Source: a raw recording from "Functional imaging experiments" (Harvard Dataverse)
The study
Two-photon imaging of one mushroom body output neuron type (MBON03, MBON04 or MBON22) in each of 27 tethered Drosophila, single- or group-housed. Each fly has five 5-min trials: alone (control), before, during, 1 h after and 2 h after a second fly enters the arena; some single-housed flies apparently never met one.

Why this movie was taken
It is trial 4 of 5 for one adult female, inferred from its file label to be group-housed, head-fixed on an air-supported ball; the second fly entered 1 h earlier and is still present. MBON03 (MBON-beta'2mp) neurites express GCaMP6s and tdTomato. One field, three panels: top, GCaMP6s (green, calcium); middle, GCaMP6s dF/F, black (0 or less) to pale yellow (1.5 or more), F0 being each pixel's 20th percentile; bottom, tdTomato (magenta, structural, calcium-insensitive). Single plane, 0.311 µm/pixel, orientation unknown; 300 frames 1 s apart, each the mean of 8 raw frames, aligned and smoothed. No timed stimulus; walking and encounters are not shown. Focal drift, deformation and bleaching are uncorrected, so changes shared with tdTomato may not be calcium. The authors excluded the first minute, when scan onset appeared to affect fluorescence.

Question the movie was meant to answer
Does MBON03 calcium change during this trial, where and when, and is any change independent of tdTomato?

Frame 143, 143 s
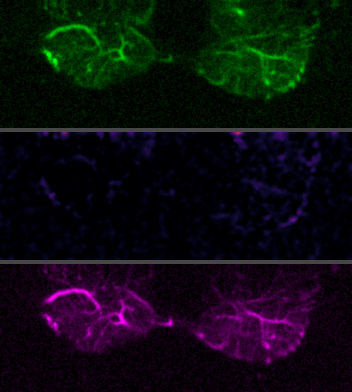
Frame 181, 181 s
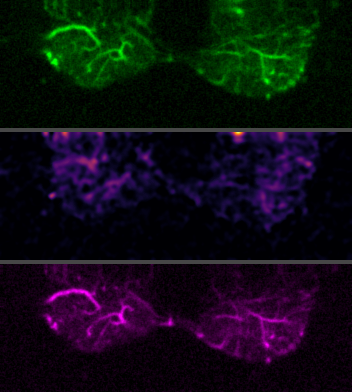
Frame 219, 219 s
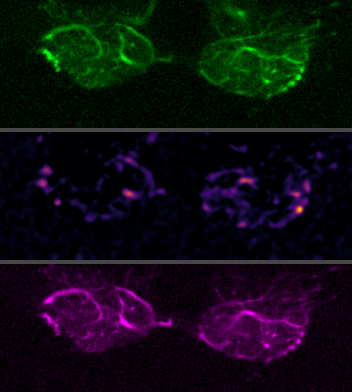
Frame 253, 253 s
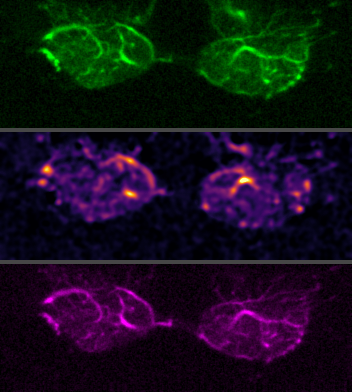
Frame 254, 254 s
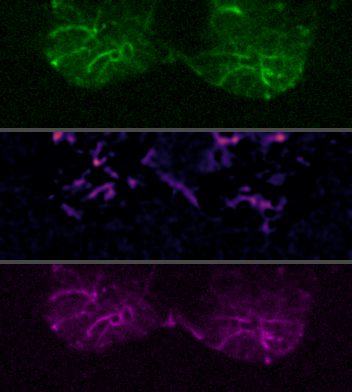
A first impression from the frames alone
The two MBON03 cells rise unequally, and the dominant side changes from event to event. The curved-branch arbor rises with weak or no partner signal at 114, 137 and 279-283 s. The partner rises almost alone at 229, 257 and 265 s and dominates at 164 s, while other events are shared. One tilted focal plane or a fixed bias in expression would favour one side consistently, so the reversals are informative. tdTomato kept nearly the same branches across the 113-114 s and 279-284 s comparisons. MBON03 is one cell per hemisphere, so side-specific Kenyon-cell input, inhibition or dopaminergic tuning could separate them (inference). It could relate to turning or to sensory input from one side, but no behaviour is shown.

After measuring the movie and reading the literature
Twin memory-output neurons fire together, but unequally
In one awake fly, the matching left and right memory-output arbors mostly brighten together but sometimes rise unequally, and in three of five recordings both sides take a turn at leading even after every brightness change shared with the structural marker is removed.

First, what could not be tested or went against the claim. No ball, companion or volumetric data were available, so neither turning nor sensory side can be tested. In the strictest analysis none of the four right-dominant events named by the first reader passes 0.15, and no sustained epoch survives in the alone or before trial. All data come from one fly.

What remains is still real. MBON03 is one output neuron per hemisphere with its dendrite in the opposite beta'2mp (PMC4273437), so two arbors in one field show both members of a pair. They mostly act together: r about 0.6 in this movie against a shift null of 0.15. On top of this is a difference. Compared with moments when tdTomato looked the same, left-minus-right GCaMP varied with SD 0.109 and tdTomato 0.020; 46 of 240 frames passed 0.15 in green, none in red. The left arbor rose 0.46 at frame 114 and 0.35 at 279 while the right rose about 0.09. Maps show whole-arbor changes in green and nearly nothing in red.

Green and red differences nevertheless correlate (0.55 here), from residual motion or from bleed-through; these files cannot say which. Removing everything linked to red, a correction that would be too harsh if bleed-through is the cause, leaves four left-dominant and two right-dominant epochs in this movie. So reversal holds, but its right-dominant half rests on frames 72-75 and 78-79, which the reader did not list. Five of ten named frames pass, all left-dominant. A tilt model explains 1% of the difference here.

Across the five trials, both directions appear in 5 of 5 by the standard test and 3 of 5 by the strict one. The three are those with a companion; order, plane and chance in one fly are equally good reasons, so I claim no social effect.

The simplest explanation is shared input plus independent variability of two cells. Side-specific Kenyon-cell, inhibitory or dopaminergic input is possible and untested. Extra labelled cells cannot be excluded, and evidence for a process crossing the midline was mixed.

The dataset record does not mention laterality, and the paper was not found. The nearest opened result is larval: output neurons can keep the side of an imposed odour, and asymmetric activation biases turning (PMC13537232). New here is only that the adult MBON03 arbors differ, in changing directions, without a timed stimulus. A trace averaged over both sides would hide this.

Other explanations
1. Tilt or focal motion. For: tdTomato PCs explain 66% (left) and 56% (right) of each side's green signal and 17% of log(L/R) here (14-37% across movies); L-R green correlates with L-R red at 0.55 here and 0.28-0.62 across movies; the named right-dominant events shrink below 0.15 when this is removed. Against: red L-R SD is only 0.022, the tilt model explains 1%, six epochs survive. As sole cause about 10%; as contributor likely.

2. Green bleed-through into red would create the same correlation (red-on-green slope 0.065), making the strict test over-correct. Bleed-through and motion cannot be separated in these files.

3. Shared input plus independent variability of two cells, with no lateral code. Compatible with everything; the simplest reading, about 55%.

4. Extra labelled cells (MBON04, MBON01), which some drivers/reporters show (PMC4273437). The driver is unknown. About 15%.

5. Fixed expression bias. Against: mean L-R between -0.010 and +0.006 in all movies; this cannot explain reversals.

6. Social effect. Standard test: asymmetry also in alone and before. Strict test: sustained epochs only in the three companion trials. This fits a companion effect, but also recording order, a different plane in alone, and chance in one fly. Cannot be decided.

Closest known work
Nearest: PMC13537232 and its preprint PMC12889419 (both opened in passages). In larvae, Kenyon cell odour responses are almost entirely ipsilateral, input neurons respond symmetrically, some output neurons keep stimulus side, and asymmetric activation biases turning. Same: left and right output neurons can differ. Differs: larva, imposed one-sided odours, presynaptic GCaMP. Left as new: reversing differences without a timed stimulus between the two adult MBON03 arbors, in one fly.

PMC4273437 (opened in passages): adult MBON-beta'2mp anatomy, no activity.

PMC4416108 (opened in passages): odour imaging of M4/6 including MBON-beta'2mp; each hemisphere "separately evaluated and treated as an independent n" where possible; no within-fly comparison in the passages read.

PMC7909955 (opened in passages): MBON11 contacts MBON03's dendrite; MBON26/27 feed steering neurons; no activity.

PMC10945696 (opened in passages): joint activation of MBON01/03/04 lowers walking speed, then upwind orientation; no lateral data seen.

PMC4860018 was tried from memory and was not open: a lead only.

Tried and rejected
Rejected: pixel noise (interleaved halves r = 0.96-0.97); a fixed lag (cross-correlation peaks at 0 s in all five); a fixed side bias; tilt as sole cause.

Not rejected: partial motion contribution, bleed-through, independent variability.

Went against my first draft: the strict test removed all sustained epochs in alone and before and all four named right-dominant events, so I withdrew "also happens when the fly is alone" as a firm claim. I also withdrew the crossing-process evidence: the measured commissure signal favoured left in 3 of 5 movies, was equal in one and favoured right here; the right dorsal green region favoured left in only 2 of 5.

Processing: a single plane can miss opposite changes elsewhere in each arbor; rigid alignment leaves deformation; averaging 8 frames blurs motion and calcium within 1 s; contrast scaling clips about 0.1% of pixels, mainly bright branches. Colormap dF/F was not used. The first 60 s were excluded, so the 300-frame excerpt did not select events, but the 0.15 threshold is mine.

